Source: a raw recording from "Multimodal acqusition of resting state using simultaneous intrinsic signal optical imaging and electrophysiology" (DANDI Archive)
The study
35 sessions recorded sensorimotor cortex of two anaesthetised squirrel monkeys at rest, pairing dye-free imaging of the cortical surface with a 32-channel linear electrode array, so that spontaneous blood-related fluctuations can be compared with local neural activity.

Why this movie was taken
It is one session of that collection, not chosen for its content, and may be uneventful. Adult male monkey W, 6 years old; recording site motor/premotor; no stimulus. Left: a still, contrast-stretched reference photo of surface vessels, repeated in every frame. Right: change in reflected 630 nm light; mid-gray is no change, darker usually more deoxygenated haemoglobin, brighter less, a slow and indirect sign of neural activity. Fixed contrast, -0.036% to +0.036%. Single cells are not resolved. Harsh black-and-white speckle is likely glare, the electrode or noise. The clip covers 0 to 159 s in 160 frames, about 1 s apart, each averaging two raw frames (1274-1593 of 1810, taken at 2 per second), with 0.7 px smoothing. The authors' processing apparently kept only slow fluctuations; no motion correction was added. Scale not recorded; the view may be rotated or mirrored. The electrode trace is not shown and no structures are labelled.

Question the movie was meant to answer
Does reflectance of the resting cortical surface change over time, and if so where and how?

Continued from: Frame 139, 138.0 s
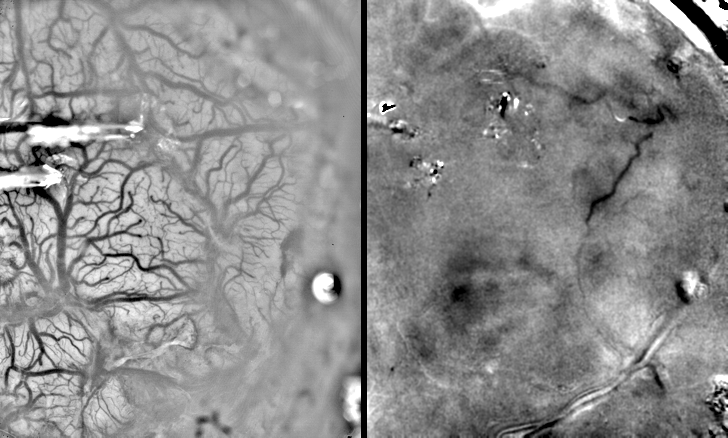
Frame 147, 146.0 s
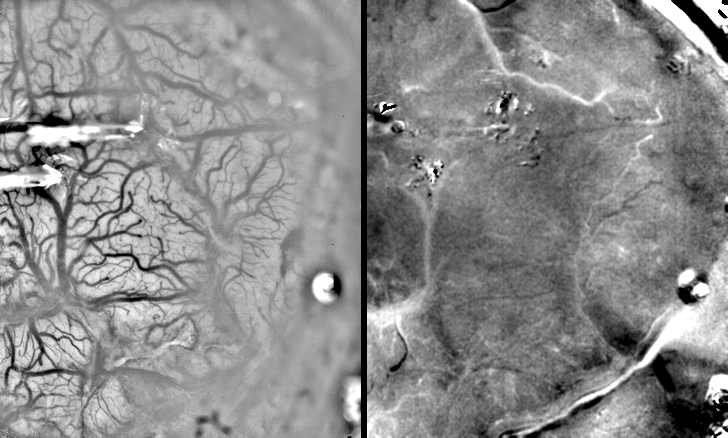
The upper branch of the central vessel clears while a branched neighbour darkens, and the two send separate streams into the same trunk. The branch loses its darkness from the tangled end at 141 s, turns pale there by 142-143 s and along most of its length by 146 s. The vessels from the tangle to the upper tree pale almost together by 144-145 s. Meanwhile a branching tributary joining near the same junction darkens from about 141 s. Around 145 s the trunk below carries a pale line on the branch's side and a dark line on the tributary's side. A shared lumen with two unlike streams is what joining veins produce, so the narrow upper branch is most likely a vein as well as the branched venule tree. The tributary lies in pale cortex, however, so its darker blood probably comes from elsewhere or reflects an earlier state.

Central cortex darkens to a peak near 142-143 s, then mostly clears by 146 s, leaving fine dark vessels that fit delayed venular drainage. The enclosed cortex fades from pale, and its corner by the band darkens, but strong displacement there makes this uncertain. The electrode-side vessel and its collecting trunk pale while adjacent tissue stays dark.

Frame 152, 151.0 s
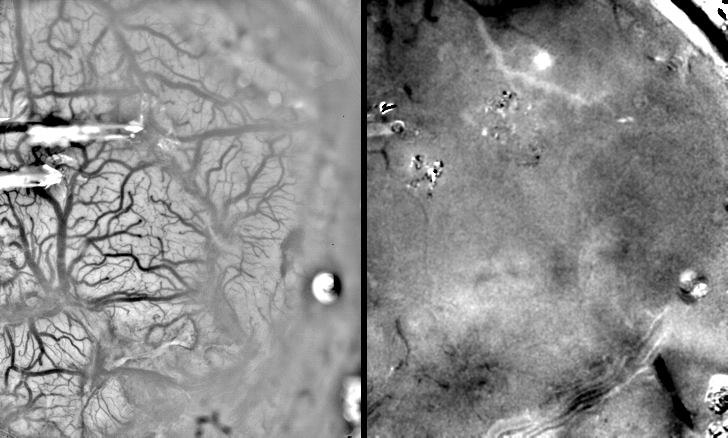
Central cortex swings toward better oxygenation or lower blood volume while a lower territory does the opposite. The central tissue pales from about 148 s, most strongly in its lower part by 151 s. A long, fine dark vessel crossing it fades over 148-150 s, supporting the delayed venular drainage suggested last time. Below, fine converging vessels darken around 148-149 s and the tissue between them fills in by 151 s. This branched pattern resembles a venule tree and its capillary bed, although arteriolar dilation could add blood volume. A compact dark focus also appears beside the central trunk from 149-150 s.

The pale path near the tangle fades, and the vessel from there to the upper tree follows, with its far stem still pale at 151 s. The upper tree's other side branch has turned dark since about 147-148 s, and by 150-151 s the large vessel that both feed is dark too, as expected if deoxygenated blood is draining into it. The branching tributary loses contrast before cortex around it darkens, so it does not simply drain that cortex. The electrode-side vessel and collecting trunk return toward neutral. The dark corner beside the band fades as displacement weakens, so it remains doubtful.

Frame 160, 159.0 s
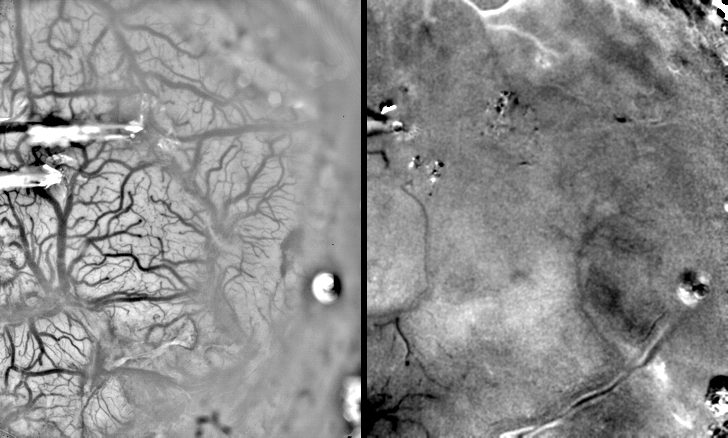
The lower territory now gives a good example of apparent venous drainage. Its dark tissue patch fades after 153-154 s while a neighbouring branched vessel tree darkens to intense by 159 s, as expected if deoxygenated capillary blood is reaching veins seconds later.

The central vessel fits drainage too. Cortex between its upper tributaries darkens from about 150 s to a peak near 154 s, and the vessel darkens with it as a narrow path from upper branch to broad band. The upper branch then clears before the trunk, like a draining pulse. The larger lower part of the enclosed cortex darkens only at 156-159 s, leaving a paler rim along the trunk; that later change is separate, through local oxygen use or added blood volume, and has not yet reached the trunk in a way that can be told apart.

The upper tree's large vessel pales before its side branch. Arterial narrowing could spread outward like this, but so could better-oxygenated blood arriving in the large vessel from another limb. The electrode-side vessel darkens beside pale tissue. Glare-spot and band reversals indicate displacement. The resting cortex thus keeps changing by territory, but without the electrode trace neural causes remain untested.

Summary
Neurons and glia consume oxygen, arterioles adjust supply, and capillaries drain into veins. Reflectance at 630 nm follows the resulting changes in deoxyhaemoglobin and, partly, blood volume. Over 159 s this resting cortex never settled: tissue patches and surface vessels reversed repeatedly over several to tens of seconds, on different clocks.

Central cortex darkened around 61, 84, 99, 124 and 142 s and recovered between. The central vessel often changed first at its tangled upstream end, then along its trunk: dark by 40 s and 89 s, with its upper branch strongly pale at 125 s. The upper tree and electrode-side vessel reversed separately.

The vessels that swing most are most likely veins. At 67-69 s two branches of the electrode-side vessel, one dark and one pale, sent separate streams side by side down one lumen, and at 145 s the central trunk carried a pale stream from its upper branch beside a dark one from a tributary. Arterial dilation would not split a lumen in this way. In anaesthetised rats, too, deoxyhaemoglobin swings follow the draining veins (PMC12715225). Vessels often failed to follow the tissue beside them, as at 73-82 s, probably because their blood came from farther upstream. Neural, vasomotor and systemic causes were not separated.

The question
The movie answers partly. Reflectance clearly changes, in surface vessels and in confined tissue territories. The central vessel's upper branch is dark at 0 s, near neutral at 46 s, dark at 89 s and pale at 125 s; the upper tree goes from dark at 46 s to pale at 89 s, dark at 125 s and pale at 159 s. Central cortex has a dark patch at 125 s that is gone by 159 s. Sign reversals along winding vessels are hard to explain by displacement, but changes at the broad band and glare spot are doubtful. The field-wide average stays almost constant while its upper and lower halves mirror each other (r = -0.97), so a shared signal was probably subtracted; a uniform systemic swing cannot be judged, and opposite signs between regions may be partly imposed. Oxygenation, blood volume and neural cause cannot be separated with one wavelength and no electrode trace.

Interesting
1. The narrow upper branch swings along nearly the same path with opposite signs (89 and 125 s), often without its side tributaries, and its signal continues as a thin stream in the trunk. Pulses of venous oxygenation from the tangle are the likeliest cause; I am confident of the pattern and fairly confident of the vein. Flow imaging, plus a wavelength sensitive to total haemoglobin, would decide.

2. Central cortex darkens again in much the same place, about 15-25 s apart from 61 to 142 s. This may be a local oscillator or a recurrent neural focus; confidence is low to moderate, because slow filtering can make noise look rhythmic. Unfiltered spectra, surrogate data and electrode power recorded there would test it.

3. Cortex on opposite sides of the trunk takes opposite states (96 and 106 s), then loses them together by 111 s. Blood redistribution or opposed neural activity could explain this; the pattern is moderately secure, but subtraction of a shared signal may have created part of it. Raw-data correlations and recordings on both sides would test it.

